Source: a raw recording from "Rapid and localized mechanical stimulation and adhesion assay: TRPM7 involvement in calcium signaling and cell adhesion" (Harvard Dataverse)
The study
The authors vibrate a soft gel beside single human umbilical vein endothelial cells (HUVECs) with a glass probe and follow intracellular calcium. One series varies the gel coating; the other compares siRNA against the ion channel TRPM7 with non-targeting siRNA.

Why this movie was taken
It is one of many recordings, collected because cells vary widely; it belongs to the non-targeting siRNA control group (electroporated 2 days earlier). The cells express Cameleon, an ECFP/YPet calcium FRET sensor, on fibronectin-coated 20 kPa polyacrylamide at 37 C. Left: DIC. Right: same field, YPet/ECFP ratio (higher = more calcium), log scale: blue <=1.5, cyan 2.0, green 2.7, yellow 3.7, red >=5. Brightness follows sensor fluorescence; colour in dim areas is unreliable. 40x widefield, about 0.4 µm per pixel (inferred). 29 unevenly spaced frames over 546 s: every 30 s to frame 5 (120 s), a pause, then 6-10 s intervals from frame 6 (202 s), and 30 s again after 366 s. The stimulus (about 207 Hz, probe 6 µm from the cell edge) falls in the pause and is not filmed; the probe's position is not logged. Fluorescence is smoothed and background-subtracted, without bleach or drift correction.

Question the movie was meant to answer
Does the calcium ratio differ before and after the stimulus and, if so, when and where?

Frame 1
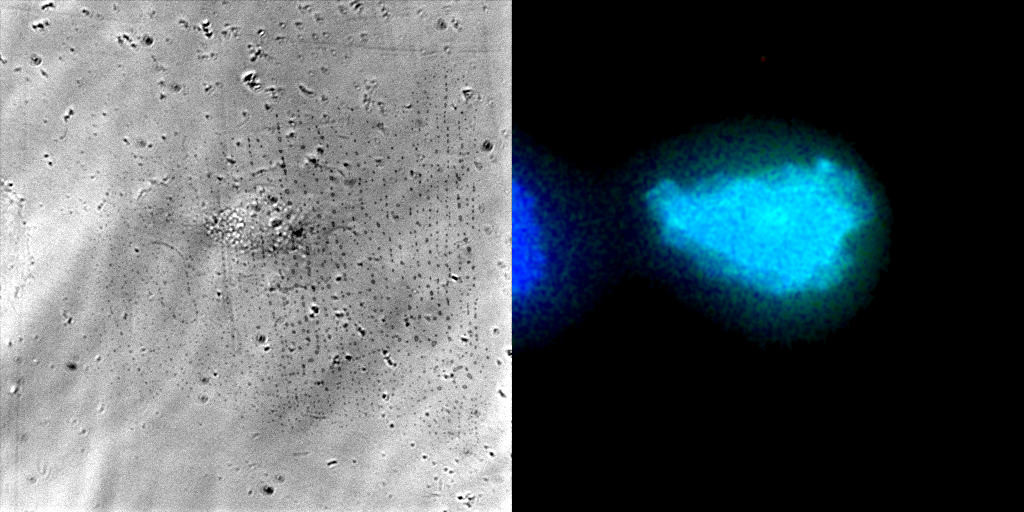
The system is an endothelial cell gripping a soft, fibronectin-coated gel through integrins, which link the matrix to its actin cytoskeleton. HUVECs normally hold cytosolic calcium near 100 nM by pumping it out across the plasma membrane and into the ER. In HUVECs vibrated this way, earlier work found that force opens stretch-activated channels and that IP3-driven ER release then spreads the rise through the cell [PMC3203865]; TRPM7 is one candidate channel. Because the siRNA is non-targeting, TRPM7 should be present. When calcium binds Cameleon, its calmodulin domain folds and brings ECFP and YPet closer, so the ratio rises. The experiment asks whether gel vibration, delivered later and off camera, leaves a calcium change that can still be seen afterwards.

For now the cell appears to be at rest. Its ratio is about 1.9 and nearly even from the tapered end to the broad end, with no hot spot or wave, although one frame cannot rule out slow oscillation. The cell is well spread, roughly 90 µm long, and thin. DIC picks out its margin mainly where it is folded: two curved ridges run along the edge of the tapered end, probably membrane ruffles. The granular cluster in its middle is probably perinuclear vesicles and organelles. A second cell seems to enter at the field edge beyond the tapered end, at a lower ratio near 1.6, but it is mostly out of view. The faint halo around the main cell is too dim to read as calcium.

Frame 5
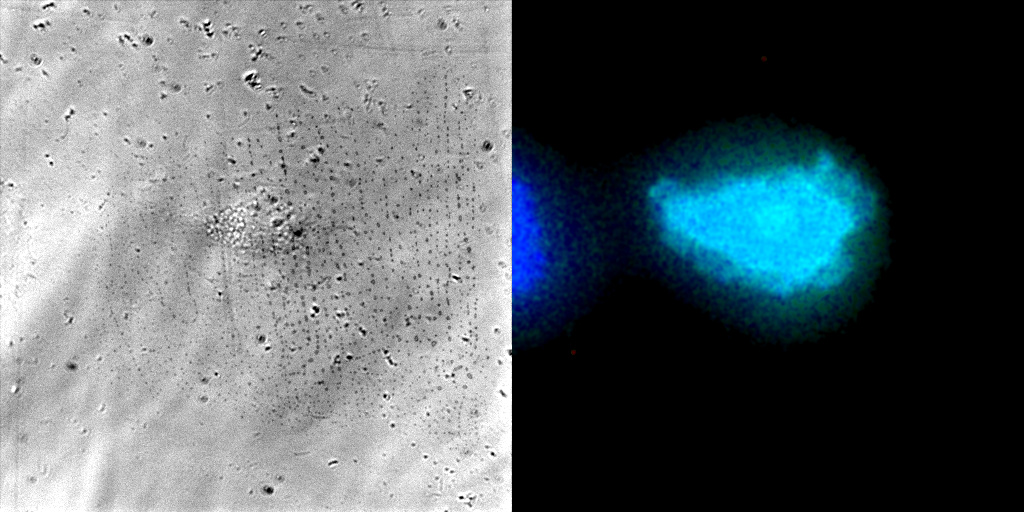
The cell holds its calcium steady through the unstimulated period. Its ratio stays at 1.90-1.91, varying by less than 1%, from tapered to broad end, with no wave or lasting hot spot, so any influx and release are probably being balanced by pumps and buffering. Five samples about 30 s apart could still miss brief spikes. By the background's schedule this fifth frame falls at about 120 s, not 78 s, and is the last before the vibration, so it closes the baseline for comparison. The neighbour also keeps its lower ratio, near 1.6.

The margin is less static at the tapered end. The ridge along one side of it fades within about a minute, and the ridge at its tip changes shape and shrinks by 120 s, while the debris on the gel stays about equally sharp. The cell is therefore probably folding and flattening ruffles, which need actin turnover, and it was doing so before any stimulus. The broad end keeps its outline, including the notch, to within about a micrometre, and the granular cluster stays in place, so the cell remodels its edge without migrating.

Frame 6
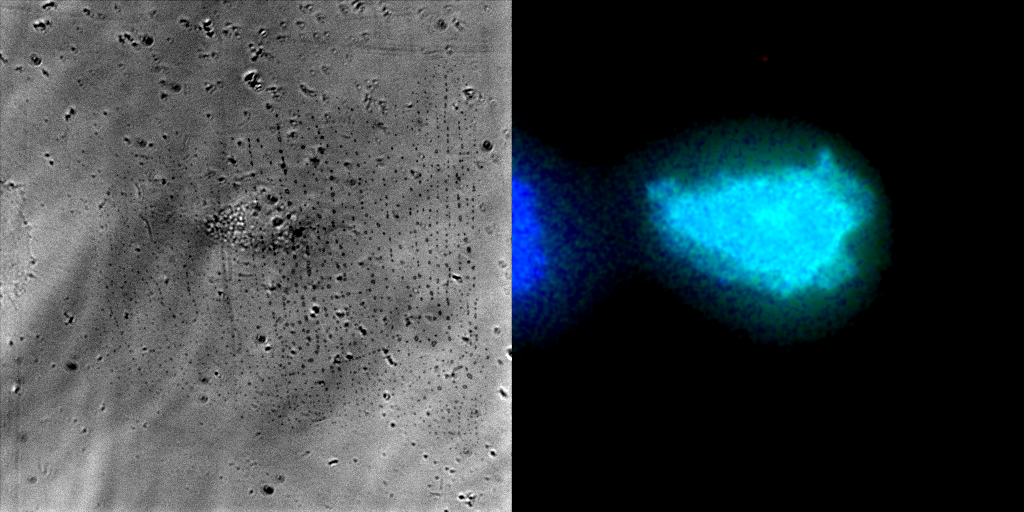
The cell comes out of the vibration with its calcium slightly raised. By the background's schedule this is the sixth frame, taken at about 202 s rather than 98 s, so it is the first view after the stimulus. The ratio is about 1.94, less than 2% above baseline; that is small, but beyond the scatter of the five earlier frames. The lift is similar from tapered to broad end, with no hot spot to mark where the probe acted, and the neighbour stays near 1.6. TRPM7 or the ER could have admitted a brief pulse that pumps mostly cleared during the unfilmed pause, or only a few channels may have opened. One frame cannot tell these from a spontaneous drift.

The margin has moved during the pause. One corner of the broad end, beside the notch, has advanced by 2-3 µm as a thin sensor-filled lamella, which makes the notch look deeper. At the tapered end the old ridge is smaller and a new curved one lies along the adjoining edge, probably a fresh ruffle. Gel debris keeps nearly the same contrast, so refocusing does not explain this; the darker DIC background mainly makes the neighbour's edge easier to see.

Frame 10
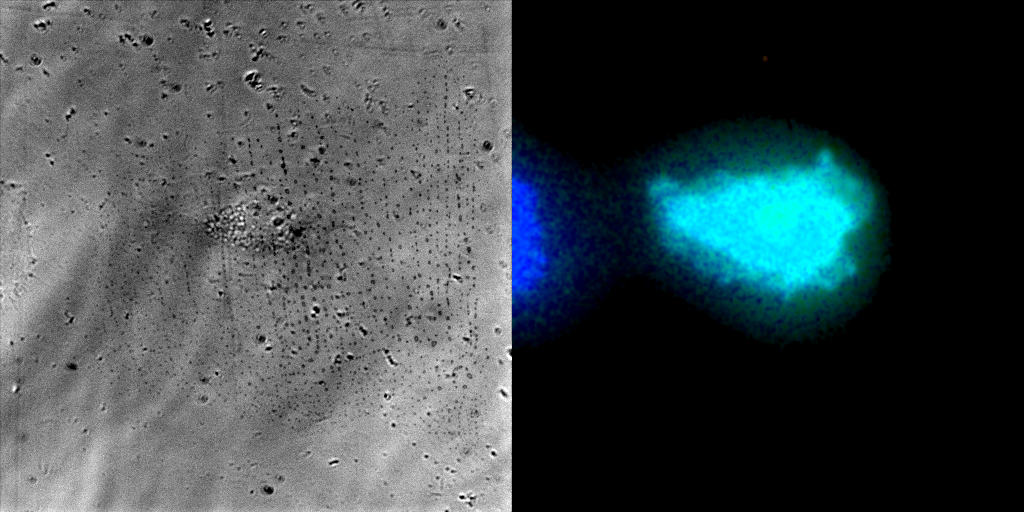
The cell's calcium is probably edging upward after the vibration. These are frames six to ten, roughly 202 to 236 s by the schedule, and the ratio climbs from about 1.94 to just under 2, some 4% above baseline. It does so in two small steps, one right after imaging resumes and one near 236 s, with a flat stretch between. The rise is nearly equal from tapered to broad end, and the highest ratio sits over the smoother oval end of the granular cluster. No front spreads from either end at this sampling, so any IP3-driven ER release has either already spread or is too weak to make a visible wave. A slow, cell-wide climb fits a small, sustained influx slightly outpacing the pumps, perhaps through TRPM7 or store-operated channels, but the movie cannot identify the route.

Unequal bleaching of ECFP and YPet could imitate so small a rise. The neighbour weakens that reading: under the same exposures it stays flat near 1.6, above the floor of the scale, though it may carry too little working sensor to be a perfect control. At the tapered end the new marginal ridge shortens to a nub and nearly vanishes over about 30 s while the gel debris stays sharp, so a ruffle is probably flattening.

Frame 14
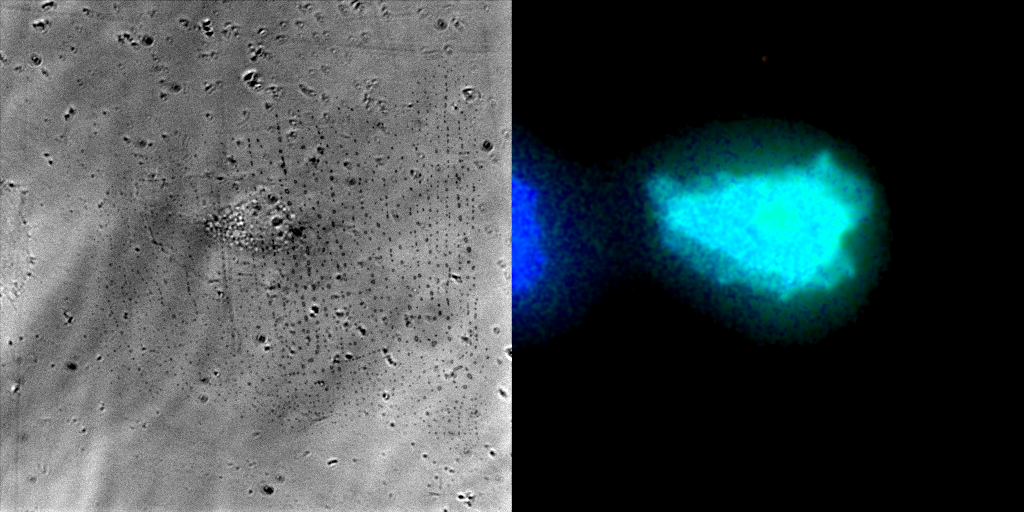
The cell holds its calcium on a small plateau, with no spike or recovery yet. By the schedule these are frames ten to fourteen, roughly 236 to 276 s. The ratio eases up from just under 2 and then stays level at about 2.0, some 5% above baseline, from tapered to broad end, and no wave crosses the cell. Such a plateau would fit pumps balancing a small sustained leak or influx. Steady unequal bleaching is a poorer fit, because exposures continue at the same pace while the ratio pauses and the neighbour does not change.

The highest ratio is still the rounded patch over the smoother oval end of the granular cluster, about 4% above the rest of the cell. This is probably the nucleus, with dark spots that could be nucleoli. Nuclear calcium usually follows cytosolic calcium [PMC8467696], and the patch was there at rest, so extra thickness, background subtraction or the sensor's local environment may explain it better than local release.

At the tapered end, a fine ridge re-forms along the cell's edge and persists. Gel debris stays equally sharp, so this is probably another membrane ruffle rather than refocusing.

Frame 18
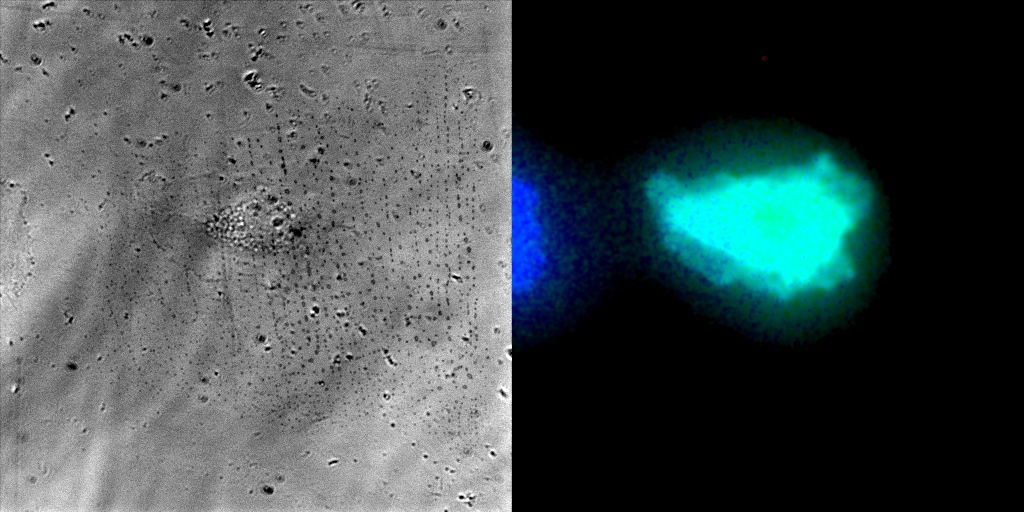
The cell's ratio starts to climb again after its pause, so calcium entry or release would have to be outpacing the pumps once more. By the schedule these are frames fourteen to eighteen, roughly 276 to 316 s. The ratio rises from about 2.0 to 2.07, now 9% above baseline, by nearly the same proportion at the tapered and broad ends; the probable nucleus is highest at about 2.15. With no spike, front or recovery, this does not resemble a single abrupt ER release, though weak release or a small influx could still drive it.

Sensor drift remains possible. YPet bleaching usually lowers this ratio, so an artefact would need, for example, preferential ECFP loss or bleaching of blue autofluorescence; a pH rise could also brighten YPet. But the climb comes in stages at a constant exposure rate, and the neighbour stays flat near 1.6, which favours a change in this cell's own state. Sampling slows after 366 s: a rise that follows frame number would suggest exposure, one that follows elapsed time calcium.

The ridge beside the tapered end fades while a crinkled one forms at its tip, so the cell probably keeps ruffling there. The granular cluster holds its position, so the cell neither contracts nor migrates grossly.

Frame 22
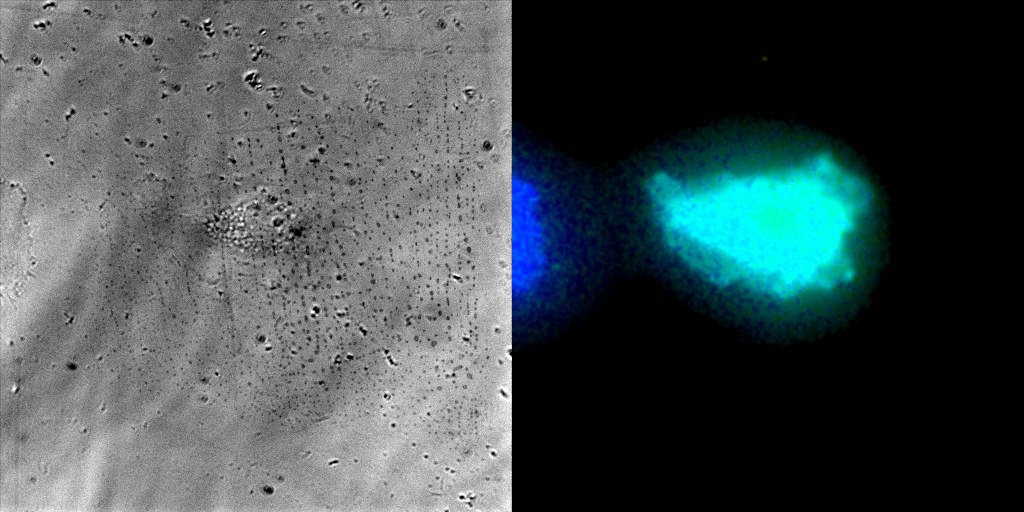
The cell's slow ratio climb has stopped and slightly reversed. By the schedule these are frames eighteen to twenty-two, roughly 316 to 356 s. The ratio holds near 2.07 for three frames, then slips to about 2.04 and stays there. If this is calcium, pumps in the plasma membrane and ER are now probably just outpacing a small influx, but two frames do not establish recovery. The dip appears within one frame; it is about 2% through the tapered and middle parts and about 1% at the broad end and probable nucleus, with no moving front, so it is not resolved as a travelling wave.

A reversal while exposures continue at the same rate weakens steady unequal bleaching as the cause of the rise. Refocusing is also unlikely to explain it, because gel debris stays equally sharp. Sampling has not yet slowed, so the exposure test still lies ahead. The neighbour remains near 1.6.

The broad end is now drawing in. The convex edge on one side of its notch withdraws by about 2 µm, and a small sensor-bright spot grows at the tip of the opposite corner. The cell could be retracting that edge while the corner stays held, perhaps by an adhesion. The granular cluster holds its place.

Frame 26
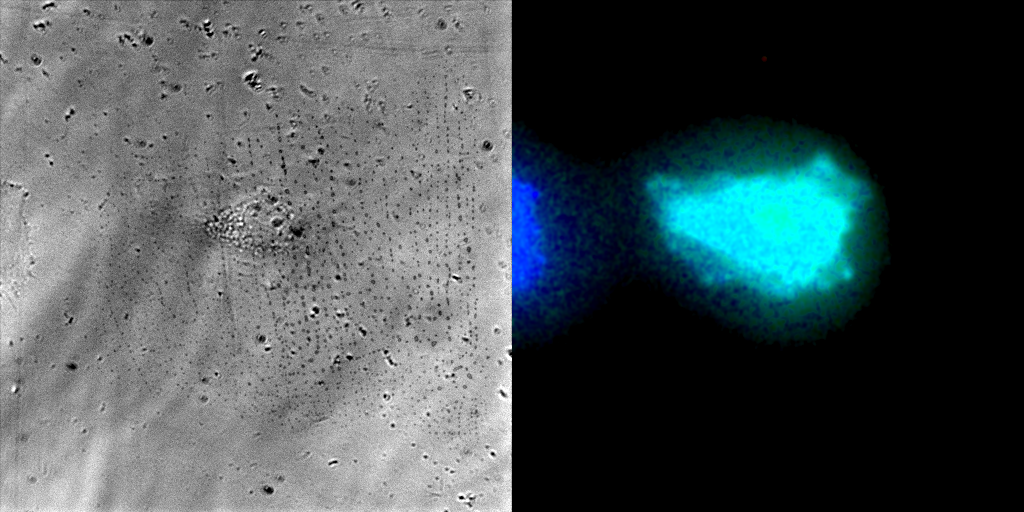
The cell's ratio keeps easing down but does not reach its starting level, so the downturn at the end of the last interval was not just a momentary dip. By the schedule these are frames 22 to 26, roughly 356 to 456 s. The ratio slips from about 2.04 to 2.0, with the fall between about 366 and 426 s and none in the last 30 s; it is still about 5% above the resting 1.90. Tapered end, body, broad end and probable nucleus all fall by a similar 1.5-2%, and the nucleus stays highest. If this is calcium, plasma-membrane and ER pumps are probably clearing part of a small excess as influx wanes, throughout the cell rather than faster in its thin parts.

The exposure test now leans toward calcium. The rise stopped before sampling slowed, and although reversible ECFP photobleaching could build up during frequent exposure and recover with longer gaps, the neighbour did not rise under the same exposures. It even drifts up by about 1% here while the main cell falls.

The broad end goes on drawing in slowly beside its notch, and the corner spot stays bright. The neighbour's edge also remodels, gathering a knob at one corner. The granular cluster holds its position, showing no gross contraction.

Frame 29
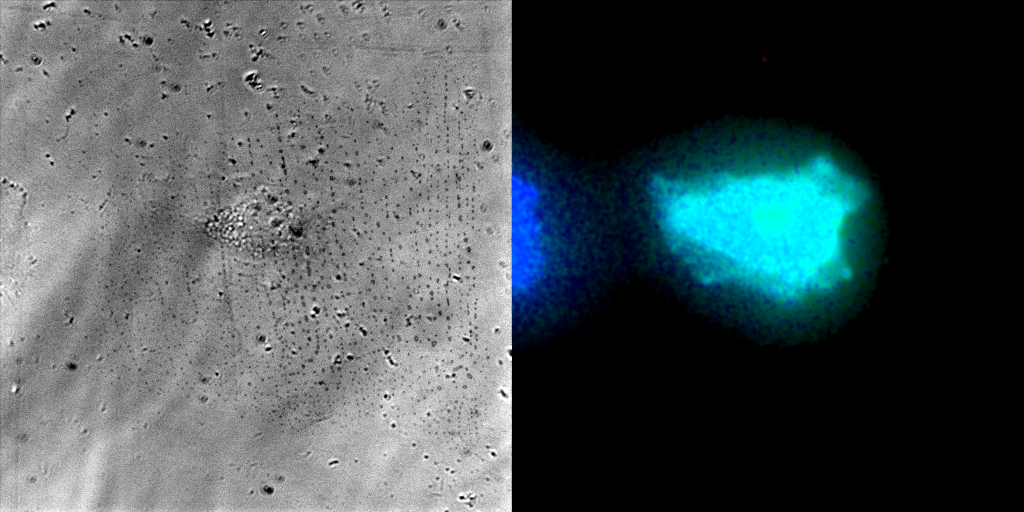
The cell's calcium fall has levelled off above its resting level, with pumps and leak probably back in balance at a new set point. By the schedule these last frames span roughly 456 to 546 s. The ratio stays at 1.99-2.01, about 5% above the 1.90 baseline, so only about half of the rise has been undone; the probable nucleus stays highest. Incomplete calcium clearance or a lasting small influx would fit. Slow sensor drift could contribute, since the neighbour also edges up, from about 1.62 to just under 1.65.

The cell's outline changes more clearly than its calcium. The broad end withdraws by another 2 µm or so, and its notch opens into a smooth concave arc between two corners. In other adherent cells, such arcs are contractile actomyosin bundles that pull on adhesions at their ends [PMC4714978], so this edge has probably retracted between anchored corners. Along one flank a small bright projection pushes out, with a ruffle in DIC. Gel debris stays equally sharp, so refocusing does not explain either. The granular cluster stays put, so this is local remodelling rather than migration.

Overall, the movie shows no large or localised calcium response after vibration, only a small, slow, cell-wide rise and partial fall of uncertain origin. A brief pulse during the unfilmed 82 s remains possible, so this control cell cannot settle TRPM7's role.

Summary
This endothelial cell grips a soft gel through integrins. It keeps cytosolic calcium low by balancing channel leak and ER release against pumps in the plasma membrane and ER, and vibration could tip that balance through TRPM7 or other routes. Cameleon reports the result as a YPet/ECFP ratio.

By the schedule, the cell stayed at 1.90-1.91 during baseline (0-120 s) and was about 1.94 at 202 s, after the unfilmed vibration. The ratio then rose throughout the cell in stages, with a plateau near 2.0 at about 246-276 s and a peak of about 2.07 (9% above baseline) at 316-336 s, without a spike or wave. It eased to about 2.0 by 426 s and ended near 1.99, so roughly half of the rise was undone. Waning influx could explain this; focus does not, because gel debris stayed equally sharp. The cell also remodelled its edge: ruffles came and went at the tapered end from the start, one corner of the broad end advanced 2-3 µm during the pause, and the neighbouring edge later withdrew by about 7 µm into a concave arc. The granular perinuclear cluster held its place, showing no detectable migration or gross contraction.

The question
Yes, slightly. The ratio differs before and after the stimulus. Baseline is frames 1-5 (0-120 s); frame 6 (202 s) is less than 2% higher, but beyond the baseline scatter. Frames 6-18 carry the rise, frames 18-20 the peak and frames 21-25 (about 346-426 s) the incomplete fall. The change is cell-wide and nearly uniform, with no visible origin or front. The change is small for this stimulus. Earlier work by the same group counted changes within 10% of basal as no response, and saw cell-wide rises in 80% of HUVECs [PMC3203865]. In three other non-targeting recordings the ratio had already risen by about 12% to more than twofold in the first frame after vibration. A large response lasting beyond 202 s is excluded; a brief pulse during the pause is not. Unequal bleaching is unlikely to be the main cause, because the neighbour stayed flat during the rise and the ratio turned down before sampling slowed. The vibration still cannot be named as the cause: a cell filmed the same day drifted up by about 13% before its own stimulus, and this movie has no unstimulated control.

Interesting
The neighbour stays far lower, at about 1.61 until 366 s, then creeps to just under 1.65 while the main cell falls. It may rest at lower calcium, but edge position or poor sensor expression could explain the level. I am fairly sure of the difference and unsure of its meaning. Calibrating both cells with ionomycin and then EGTA would test it.

The probable nucleus keeps the highest ratio, about 3% above the rest of the cell at rest and 4% at the peak. Two other recorded cells also show a distinct, higher-ratio nuclear region. Nuclear calcium may be handled differently, though thickness or sensor environment is more likely. My confidence is low. A nuclear dye, confocal imaging and a calcium-insensitive Cameleon would separate these.

The broad end withdraws into an arc between two corners, most clearly after about 316 s, when the ratio is near its peak and then falling, while a flank pushes out a small projection late on. Calcium can activate myosin through myosin light-chain kinase, so a small lasting rise might have tightened this edge. I am confident of the retraction and not of its cause, since the edge was already ruffling before vibration. Imaging labelled actin and paxillin, with traction measurements, blebbistatin and an unvibrated control, would test it.

